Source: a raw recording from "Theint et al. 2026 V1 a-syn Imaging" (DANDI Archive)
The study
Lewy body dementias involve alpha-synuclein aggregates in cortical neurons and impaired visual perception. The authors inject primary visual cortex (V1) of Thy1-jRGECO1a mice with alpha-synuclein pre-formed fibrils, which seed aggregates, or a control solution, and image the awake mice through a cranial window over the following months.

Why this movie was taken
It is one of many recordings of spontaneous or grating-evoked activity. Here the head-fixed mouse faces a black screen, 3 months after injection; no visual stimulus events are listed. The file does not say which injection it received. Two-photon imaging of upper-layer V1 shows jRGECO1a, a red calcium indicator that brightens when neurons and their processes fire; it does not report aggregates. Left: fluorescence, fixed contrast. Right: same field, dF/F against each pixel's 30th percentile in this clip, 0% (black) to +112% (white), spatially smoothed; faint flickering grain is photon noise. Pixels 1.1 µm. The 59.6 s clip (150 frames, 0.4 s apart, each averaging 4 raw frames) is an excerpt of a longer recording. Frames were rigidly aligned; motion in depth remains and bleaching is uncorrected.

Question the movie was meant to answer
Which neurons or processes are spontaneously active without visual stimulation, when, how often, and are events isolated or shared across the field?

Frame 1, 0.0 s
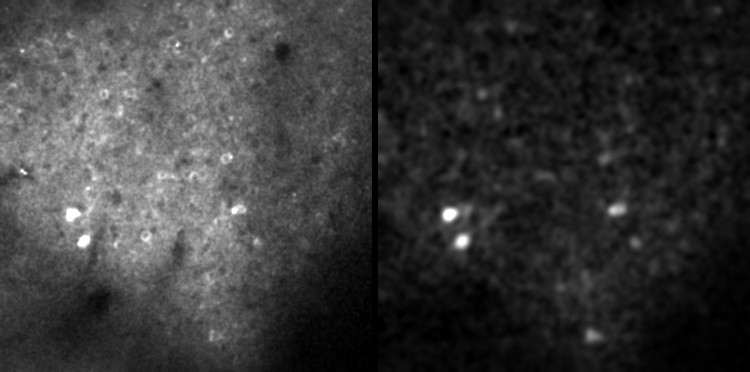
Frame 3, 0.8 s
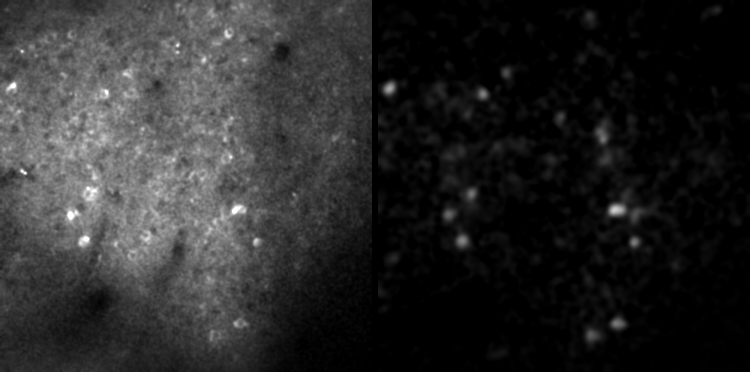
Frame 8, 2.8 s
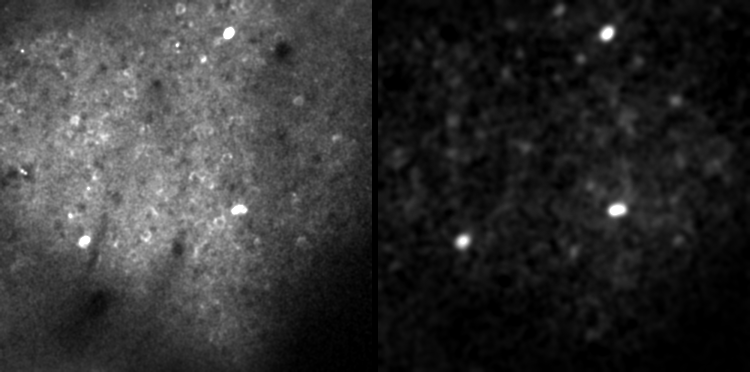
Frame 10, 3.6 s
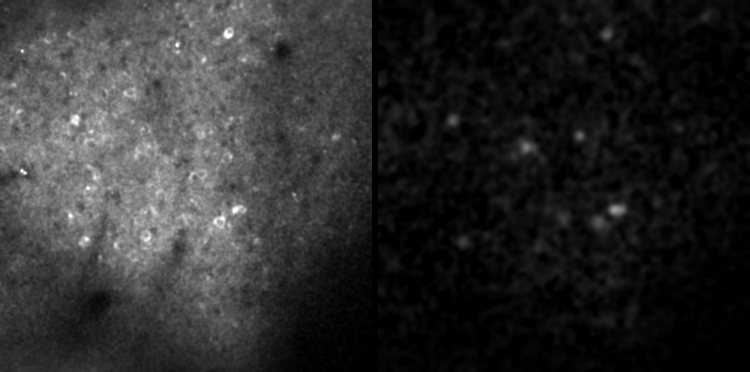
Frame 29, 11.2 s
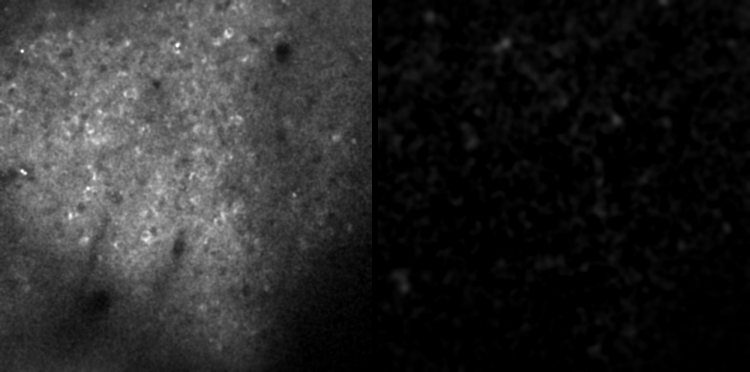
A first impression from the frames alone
The same small soma looks like a late follower in three separate field-wide events. Seen: after the opening event it goes from weak at 0.0 s to the top of the scale at 0.4 s and is fading by 0.8 s. It is dark at 28.0 to 28.8 s but weakly up at 29.2 s. It is barely visible at 34.8 s, climbs at 35.2 s and is the brightest cell at 35.6 s. The notes treated these as unrelated late recruits, but the position matches in the close-ups. The leading pair is already falling each time. Inference: late firing may be partly cell-specific and reproducible, giving a leader-to-follower order slower than 0.4 s within an event that has no spatial wave. Against it, the 29.2 s signal is weak, the 0.0 s onset is cut off, and the cell is not visible in the 57.6 s event.

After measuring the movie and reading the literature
A small neuron peaks late in shared bursts
In one minute of resting activity in a mouse's visual cortex, one small neuron brightened in three of four large shared bursts and peaked after the burst began each time, but its delay varied and many other neurons were equally late, so it is not shown to be a special follower.

Two tests come first because they limit the claim. The cell is not later than its peers (mean rank 0.645, p=0.18), and the full 10 Hz recording needed for exact latencies was unavailable.

Resting visual cortex shows brief moments when the field brightens and a few neurons flash. The first reader noticed one small soma that seemed late in three of them. It is real and is one cell: its footprint matches at 0.87-0.98 in clear frames against at most 0.52 in quiet frames, and after full neuropil subtraction it peaks at frames 2, 74 and 90 at 121, 28 and 93% dF/F with 4.3% noise. It joins 3 of 4 large events; an equally large neuropil rise at 57.6 s gives nothing (z -0.3), which also argues against background leak. It falls to 0.41-0.50 of peak within 0.4 s, so slow indicator kinetics (half-decay 110-180 ms) do not explain lateness.

"Late" needs trimming. The cell is already slightly active at each onset, marginally at 28.0 s, so its peak, not clearly its onset, is late. Lags are at least 0.4, then 1.2 and 0.8 s. Only two events have a complete onset, because the excerpt cuts the first. Averaging four raw frames blurs timing by up to 0.4 s but cannot create the longer lags. Clipping blurs the leaders, two of which sometimes peak a frame after onset.

Its firing is tied to events more than shifted traces predict (p=0.007-0.027), but it was picked by eye: of 77 cells with any late peak, 2 score as well and correction removes significance. Four cells are late in all three events; permuted latencies give 4.6.

The wider idea fares better, in this clip. Relative latency correlates between events over 40 of 141 cells (102 pairs, r=0.43, common-shift p=0.007) and 25 cells in separated events (r=0.57-0.58, p=0.016). No single event or cell carries it, but it drops to 0.33 with equal weight per cell and 0.23 (p=0.04) without busier cells. Of five other movies, one reached p=0.024 on ten pairs, one was borderline, three were null. The cell cannot be sought elsewhere: fields do not match.

Ordered recruitment is known: awake layer 2/3 visual cortex sequences on about a 1 s scale persist for days (PMC8376248). What is new is only this instance. The preprint could not be opened. Cause, wiring and injection effect are untested. Verdict: observation right, coarse order plausible in one clip, special follower not shown.

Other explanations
1. Independent firing that happens to fall in events (~12%). For: 3 events, one cut off, cell picked by eye, no response in 1 of 4 large events, and no survival of correction over 77 cells. Against: single-cell shift p about 0.007-0.027; all 12 active frames lie in the three events or the third event's follow-up.
2. A true, cell-specific late follower (~18%). For: late peak in 3 of 3 events joined; population latency correlation. Against: lags 1, 3, 2; weak activity in onset frames; rank p=0.18; 4 always-late cells observed against 4.6 expected from permuted latencies, P=0.77.
3. Slow indicator or calcium kinetics in this cell (~3%). Against: falls to 0.41 and 0.50 of peak in one 0.4 s frame; Thy1-jRGECO1a half-decay is 110-180 ms (PMC6181368).
4. Neuropil leak, motion in depth or different cells (~2%). Against: stable footprint; an equally large neuropil rise at frame 145 gives z -0.3. The frame-71 onset signal could still be leak.
5. Processing. Four-frame averaging blurs timing by up to 0.4 s, so the >=0.4 s lag of event 1 and any order finer than one frame are unsafe; it cannot make the 0.8 and 1.2 s peaks. The excerpt cuts off the first onset. Clipping can shift leader peaks by about a frame. The 30th-percentile baseline scales amplitudes, not peak times. There is no projection: single plane.
6. Leaders look early because they are busy: the lower left leader exceeds 6 SD in 25 frames and the distant cell in 49, the target 5 SD in 12.

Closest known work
Nearest: PMC8376248 (passages read): awake mouse L2/3 visual cortex, two-photon, spontaneous and evoked; seqNMF with ~1 s windows finds temporal sequences of neurons that persist across days. Same area, state and time scale. Left as new here: only this instance in a Thy1-jRGECO1a mouse of the injection study, in 1 clip, with cross-event latency correlation as the measure; no new kind of phenomenon.
PMC4815764 (passages read): cultured cortical neurons; repeating burst patterns with partly shared sub-population order; cites leader neurons and Luczak et al. in vivo work, which I did not open. Differs: in vitro, electrodes.
PMC4168681 (passages read): auditory slices, UP-state packets; related mechanism only.
PMC6557841 (passages read): V1 L2/3 spontaneous coupling by cell type, mostly zero lag; SST lag sought only within 0.2 s.
PMC6181368 (passages read): indicator kinetics, used as a control.

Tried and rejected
First segmentation used a median-based noise estimate and missed the busy leaders; it gave p=0.013-0.067 for the target and population r=0.25 (shift p=0.075) in the main movie. Second kept several outlines around bright cells, inflating r to 0.50; duplicates were merged and neuropil fully subtracted for the quoted values. Target shift p varied with segmentation: 0.013-0.067, 0.006-0.027, 0.007-0.02. In a check 'lead1' is the lower soma near (83,241) and 'lead2' is empty tissue; ignore the latter. Always-late cells exceed a shift null (4 vs 0.30) but not a latency permutation (4.6), so that count shows co-activation, not order. Cross-correlation with neuropil rises is marginal (p=0.035-0.049 at lags 1-3, uncorrected). With only the three events 71, 88, 145, too few pairs (5-7) exist for a population test. Sister-movie cell search failed at registration. Raw 10 Hz latency could not be tested.

